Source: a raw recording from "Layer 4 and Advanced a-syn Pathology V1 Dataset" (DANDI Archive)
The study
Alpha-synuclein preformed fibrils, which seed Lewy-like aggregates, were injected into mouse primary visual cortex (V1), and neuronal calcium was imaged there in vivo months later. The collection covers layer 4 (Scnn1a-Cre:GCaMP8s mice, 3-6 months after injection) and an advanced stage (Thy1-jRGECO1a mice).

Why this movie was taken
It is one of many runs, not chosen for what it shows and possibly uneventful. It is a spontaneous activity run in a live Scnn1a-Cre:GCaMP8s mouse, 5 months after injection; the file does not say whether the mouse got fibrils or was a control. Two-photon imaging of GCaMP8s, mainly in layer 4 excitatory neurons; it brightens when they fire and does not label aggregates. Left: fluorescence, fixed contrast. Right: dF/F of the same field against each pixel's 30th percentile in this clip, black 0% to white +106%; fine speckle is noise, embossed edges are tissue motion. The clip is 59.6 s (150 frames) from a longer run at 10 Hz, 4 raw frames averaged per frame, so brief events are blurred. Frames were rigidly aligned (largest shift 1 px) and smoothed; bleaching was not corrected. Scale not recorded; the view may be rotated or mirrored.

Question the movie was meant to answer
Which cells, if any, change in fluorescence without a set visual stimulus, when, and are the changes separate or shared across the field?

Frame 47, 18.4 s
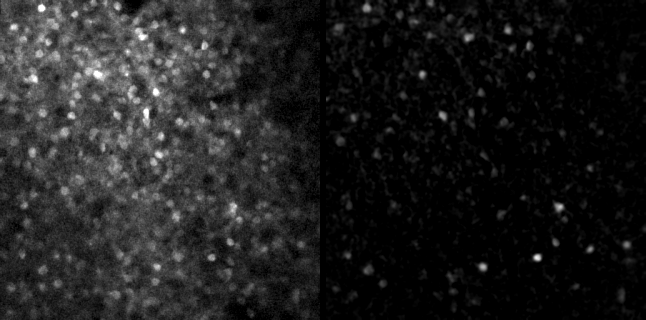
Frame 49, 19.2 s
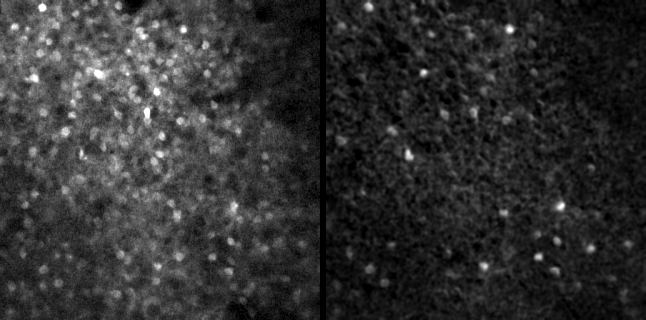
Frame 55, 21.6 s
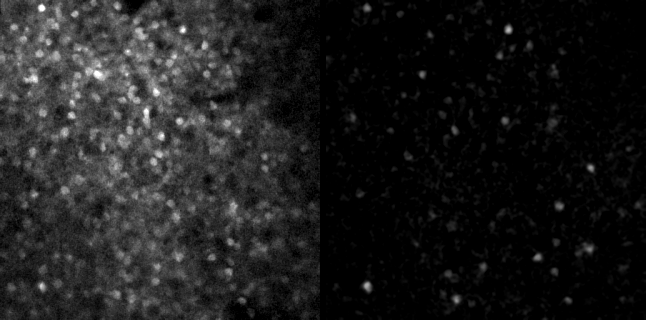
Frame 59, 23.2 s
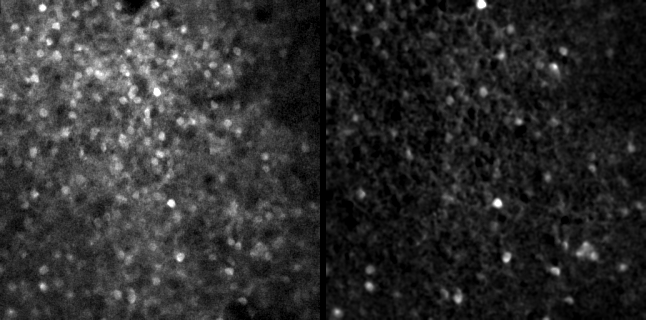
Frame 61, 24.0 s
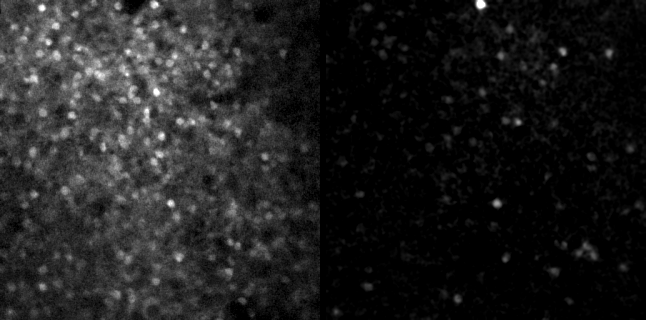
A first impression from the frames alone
Field-wide exchange of the active layer 4 set near 22 s without a population burst. About twenty cells that had been active for much of the first 21 s fall toward baseline while about thirty nearly silent ones rise within roughly 2-3 s. The notes count about 55 of 378 somata switching, against 10-23 between other periods. The two sets are intermingled, onsets are staggered, and total activity is replaced rather than raised. A switch in gaze, brain state or thalamic input, with inhibition silencing the earlier set, could do this (inference). Streaking at 22.8 s and dark cell outlines at 23.2 s leave a small focus shift as the main rival.

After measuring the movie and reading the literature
Active neurons swap for another set near 22 s
In a mouse visual cortex recorded without a set stimulus, 47 of 306 measured cells fell quiet and 50 intermingled cells became active around 22 s while overall activity barely changed, and a similar swap appears in three of five other recordings, but its cause is unknown.

What could not be tested comes first. No z-stack, eye, pupil or running record exists here, so a small focus drift is not fully excluded and the cause of the switch is unknown. Injection status is not given; nothing here concerns synuclein.

What is seen: for the first 21 s most activity comes from one sparse set of cells, and around 22 s another takes over. Of 306 somata, 47 fall and 50 rise by more than 0.1 dF/F. The bulk of the fall takes about 2 s (half-fall 21.9 s). The rise is centred at 22.15 s, but single onsets spread to 30 s. Total activity is nearly unchanged, the sets are intermingled, and they overlap no more than chance. Independently shifted cells reach 69 switches at the 95th percentile; the movie has 102. The reader's description holds.

Is it focus? Evidence is mixed. Quiet pixels change most near 22 s, and 19 of 101 never-active cells shift, more than at six other boundaries (2-15). Against focus, 1% of the quiet-pixel change is motion-like, versus 32% in the grating movie, where 65-67 of 148 static cells move. Injected blur or field mixing gives lopsided, mostly falling counts, unlike the balanced swap, but is only a crude stand-in for axial motion. Thirteen of 47 silenced cells fire again; 34 do not. I put neural turnover at about 80%.

Does it repeat? Yes in 3 of 5 movies opened, from three mice including this one, each with a motion share of 1.3% or less. A fourth, the grating run, is contaminated by motion. The fifth, from the same mouse, has no two-sided exchange at the main window. Main's exchange (9.8 per 100 cells) lies within the others' range (5.9-12.2). What differs is steadiness away from the switch: median overlap of consecutive active sets is 0.42, against 0.08-0.25 elsewhere.

Inhibition silencing the first set is the reader's inference and is not shown. A saccade alone would be surprising: about 5% of cells respond under a gray screen, fewer in layer 4 of V1, whereas 97 of 306 switch here; a lasting change in what the eye sees remains possible.

The nearest paper opened, PMC11015011, already pairs activated with inactivated cells during gratings, and PMC8376248 describes spontaneous layer 2/3 ensembles. What is left is a layer 4, unstimulated example. Frame averaging blurs timing and the 60 s excerpt hides recurrence, but neither could create the swap.

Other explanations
Axial focus step (about 15%, the main rival). The deciding test, matching to a z-stack, cannot be run: none exists and the sister movies are other fields (correlation 0.2 or less). For: quiet-pixel variance excess 2.25 against 1.35-1.52 elsewhere; 19 of 101 static cells shift. Against: 1.0% of the change lies in fast-motion modes and 0.8% in gradient/Laplacian templates, against 32% at two boundaries of the grating movie, where 65 and 67 of 148 static cells shift. Injected blur, or mixing in an unrelated field, moved static cells one way and gave lopsided counts (e.g. blur sigma 1.0: 11 up, 60 down), unlike 53/44. These are crude stand-ins: real z motion can be two-sided, and a slow drift need not lie along fast modes. The excess may be weak activity or normalisation halos (inference).

Lateral motion (under 2%): residual shifts 0.5 px or less, no step. Bleaching or scaling (under 2%): two-sided, abrupt, survives without annulus subtraction or local-ratio normalisation. Chance coincidence of independent slow cells (under 2%): a check. Splice (under 1%): no frame discontinuity. Fibril pathology: untestable, injection status not stated.

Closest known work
Nearest opened: PMC11015011 (passages). Same: awake mouse visual cortex ensembles pair coactive 'onsemble' with simultaneously inactivated 'offsemble' cells. Differs: drifting gratings, peak effects 400-450 ms after ensemble onset; passages read do not describe a multi-second spontaneous exchange in layer 4.

PMC8376248 (opened, passages). Same: spontaneous ensembles (static blue screen) and cells with opposite locomotion correlation. Differs: layer 2/3, stability over weeks; no abrupt exchange in passages read.

PMC10506534 (opened, passages). Saccade-responsive cells, about 5% under gray screen and scarcer in layer 4 of V1; relevant to the gaze explanation.

PMC11460823 / PMC11014582 (not opened, abstract): metastable ensembles in auditory cortex.

Left as new: only that a near-total exchange at near-constant activity is seen in Scnn1a-Cre (mainly layer 4) V1 cells without a set stimulus. My search was limited to open PMC abstracts.

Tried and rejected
Sister movies as a z reference: different fields. Quiet-pixel change alone: peaks at or near the chosen switch in five of six movies, so it does not separate focus from activity; motion modes, static cells and injected blur/mixing were added. Sixteen-second windows: trend-sensitive, so 4.8 s windows are used for significance.

Could processing have made it? The fluorescence panel was used, not the dF/F panel, so its 30th-percentile baseline is not involved; my own traces use a per-cell 30th percentile, which cannot change a difference's sign. Averaging 4 raw frames blurs onsets and hides brief events and order but cannot replace one set by another. Sixty seconds cut from a 300 s run leaves 22 s before and 38 s after, so recurrence and rarity cannot be judged; how the excerpt was chosen is unknown. Frame-mean flicker (CV 5.8%) was removed by local normalisation, which can create faint halos around switching cells. PMC6525101 could not be opened.

